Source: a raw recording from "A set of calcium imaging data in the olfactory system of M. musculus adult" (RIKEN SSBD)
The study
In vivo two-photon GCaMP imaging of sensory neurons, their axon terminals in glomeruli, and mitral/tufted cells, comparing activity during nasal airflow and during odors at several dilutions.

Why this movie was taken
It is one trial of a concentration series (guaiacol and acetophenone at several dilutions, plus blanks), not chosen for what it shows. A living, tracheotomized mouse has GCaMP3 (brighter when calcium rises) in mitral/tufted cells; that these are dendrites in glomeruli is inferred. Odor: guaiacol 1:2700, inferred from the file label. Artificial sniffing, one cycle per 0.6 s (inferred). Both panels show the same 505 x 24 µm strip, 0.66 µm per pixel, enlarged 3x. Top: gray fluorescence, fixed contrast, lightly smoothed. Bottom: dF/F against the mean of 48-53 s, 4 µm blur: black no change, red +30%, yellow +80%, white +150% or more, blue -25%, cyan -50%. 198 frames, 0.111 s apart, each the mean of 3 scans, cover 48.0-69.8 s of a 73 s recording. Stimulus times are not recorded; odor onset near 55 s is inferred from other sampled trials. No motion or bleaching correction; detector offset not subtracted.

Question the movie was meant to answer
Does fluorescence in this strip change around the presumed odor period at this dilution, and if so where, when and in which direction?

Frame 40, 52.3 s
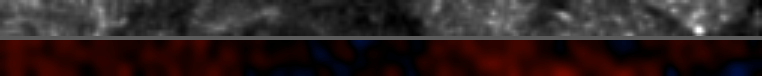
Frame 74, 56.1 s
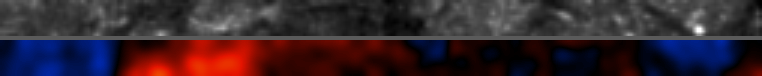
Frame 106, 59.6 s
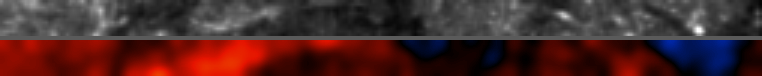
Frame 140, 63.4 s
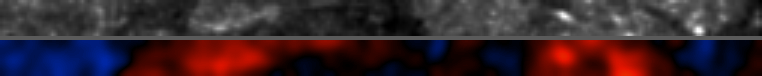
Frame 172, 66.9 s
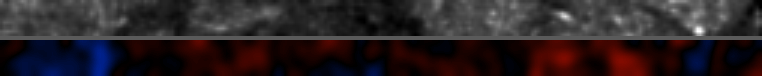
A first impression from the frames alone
Neighbouring glomeruli separate in sniff phase during the response, and more so with stronger odor. Notes (measured traces): the two stretches peak together in each 0.60 s sniff at rest. During the response the end tufts peak about 0.1 s earlier, having advanced about 0.06 s while the neighbour lagged about 0.06 s. The blank lacks this split, and the end-tuft advance grows at 1:300 and 1:100. Frames: at 59.6 s both are raised, but 0.1 s later the end tufts have mostly fallen while the neighbour stays high. Inference: guaiacol may shift mitral/tufted timing in opposite directions in adjacent glomeruli, a phase code on an airflow-driven carrier. Caution: the shift is close to the frame interval, and a sustained calcium level with slow indicator decay can delay an apparent peak.

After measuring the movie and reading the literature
Odor shifts sniff timing oppositely in neighbouring glomeruli
Two neighbouring patches of one mouse's olfactory bulb brighten together with every sniff of clean air, but in all three guaiacol trials one peaked earlier and the other later, and the gap was wider (0.12, 0.19 and 0.24 s) in the stronger-odor trials.

Not tested: same-dilution repeats, randomised order, the pump signal and unaveraged scans are unavailable, so dose dependence and cause stay open.

In this tracheotomized mouse every artificial sniff makes the mitral/tufted neuropil brighten and dim. Before odor, two neighbouring stretches, A at the left end and B beside it, do so within 3 ms of each other. During guaiacol 1:2700 A peaks 47 ms before its own rest phase and B 69 ms after, a 119 ms split in a 600 ms cycle, in 8 of 8 sniffs.

The split appears in 3 of 3 guaiacol trials: 119, 194 and 244 ms at 1:2700, 1:300 and 1:100. It is absent in the one blank (13 ms) and the one acetophenone trial (-1 ms, a weak negative, since both patches are suppressed and sniff lags scatter). Fit-free peak times give 115, 195, 253 and, in the blank, 20 ms. The shift changes sign within a few pixels at the visible border.

The main worry was that raised calcium delays the apparent peak. The blank answers it: B rises there too, for unknown reasons, yet does not lag. Slow decay cannot make A earlier, and unequal decay constants remove only about 20-30 ms. Lateral motion is negligible and nothing saturates. Scan averaging blurs both patches alike. An error in the assumed sniff period moves absolute shifts by about 13 ms per millisecond but leaves the split. A third stretch is delayed by guaiacol but advanced about 110 ms by acetophenone. I take the opposite shifts in this pair as neural and odor-evoked (about 90%).

A's advance is ordered with concentration in 3 of 3 trials (47, 99, 145 ms) while B's delay is 69-92 ms. Three values fall in order by chance one time in six. At equal brightness A is still about 51 ms early at 1:2700 and 155 ms at 1:100, so brightness is not the driver. But the advance also drifts from 66 to 120 ms within the 1:300 trial, some split persists after the odor, and file numbering runs strong to weak, so adaptation or order remains possible (a check shows adaptation and concentration act alike on mitral/tufted responses). A fixed odor component on a constant carrier does not reproduce A. What drives the carrier was not tested.

The phenomenon is not new. The source is very probably Iwata, Kiyonari and Imai 2017, which I could not open; PMC12506969 summarises it as odors shifting the phase of mechanosensory oscillations. The nearest paper I opened, PMC7378796, describes odor-evoked phase advance in mitral cells. I recall, unverified, that the 2017 paper calls the shifts concentration invariant; only the dose-ordered advance might add to it.

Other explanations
1. Sustained calcium or slow indicator decay delays the peak (under 5%). For: B is raised when it lags. Against: in the blank B rises about 0.4 with an even larger sniff amplitude (0.215) and no lag (+4 ms); A advances while raised; decay constants of 0.3 versus 1 s change the split from 118 to 100 ms, 0.2 versus 0.8 s to 91 ms. By calculation a single-exponential decay slowing from 0.2 s to infinity adds at most about 42 ms. Same-kernel deconvolution leaves the split unchanged by construction, so it is no independent evidence.
2. Averaging of three scans, frame sampling, smoothing or excerpting (under 2%). The three-scan mean blurs both patches equally and cannot separate them; 5.4 frames per sniff give varying phases; the split spans 1-2.2 frames in every sniff. Display blur only softens the border. Unaveraged scans were not available.
3. Motion or focus (about 2%). Image shift SD about 0.05 strip pixel or less in guaiacol and blank trials; not measurable in the acetophenone trial; axial motion untested.
4. Pump-clock drift: cannot move neighbours oppositely, and the split changes by 1 ms or less with the assumed period. It does limit the absolute shifts: about 13 ms per 0.001 s, so B's +69 versus +92 ms are not securely different.
5. Trial order or adaptation, instead of concentration, orders A's advance (about 35%). File numbers 18, 19, 21 run strong to weak; the advance drifts within the 1:300 trial. Not excluded.
6. Valve or flow event rather than odor (about 4%): blank and acetophenone lack the A/B split, but only one of each.

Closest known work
Nearest opened: PMC7378796 (in part): patch and GCaMP sniff-locking; says mitral cells use phase advance while tufted cells modulate rate (citing Fukunaga 2012, Igarashi 2012). Same - odor-evoked advance. Different - no dilution series on neighbouring glomeruli in the passages read.
Nearest overall: Iwata et al. 2017 (NOT opened; described in PMC12506969): same - odor shifts the phase of sniff-driven mitral/tufted oscillation. Whether adjacent glomeruli move oppositely, and dose dependence, could not be checked.
PMC12506969 (opened in part): cites the above; interneuron imaging, no such pair in the passages read.
PMC4672005 (opened in part): mitral/tufted spike latency against concentration and adaptation in awake mice; the two act similarly, which keeps the adaptation rival alive. Different - units, not glomeruli.
PMC6597857 (opened in part): artificial-inhalation imaging of temporal dynamics; passages read show no phase split by dose.
PMC12236928 (opened in part): early activation consistent across concentrations, later responses vary.
Left as possibly new: only the dose-ordered advance of A beside B's roughly level delay.

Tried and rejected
Trial 20 (probably an intermediate dilution): not in the list. First motion script crashed, rerun; registration failed in the acetophenone trial, so motion there is unmeasured. Fixed-phase odor vector plus unchanged carrier: does not explain A. Same-kernel deconvolution: uninformative for relative phase. Region D (x 110-130): too little rest modulation. Reference stretches N and E as a clock: weak and themselves shifting (N +38 ms even in the blank), so not relied on. Acetophenone A and B: single-sniff lags scatter from -73 to +49 ms, so that trial is only a weak negative. Brightness level as the driver of A's advance: rejected by level-matched blocks. Searches for an open copy of the source paper failed.

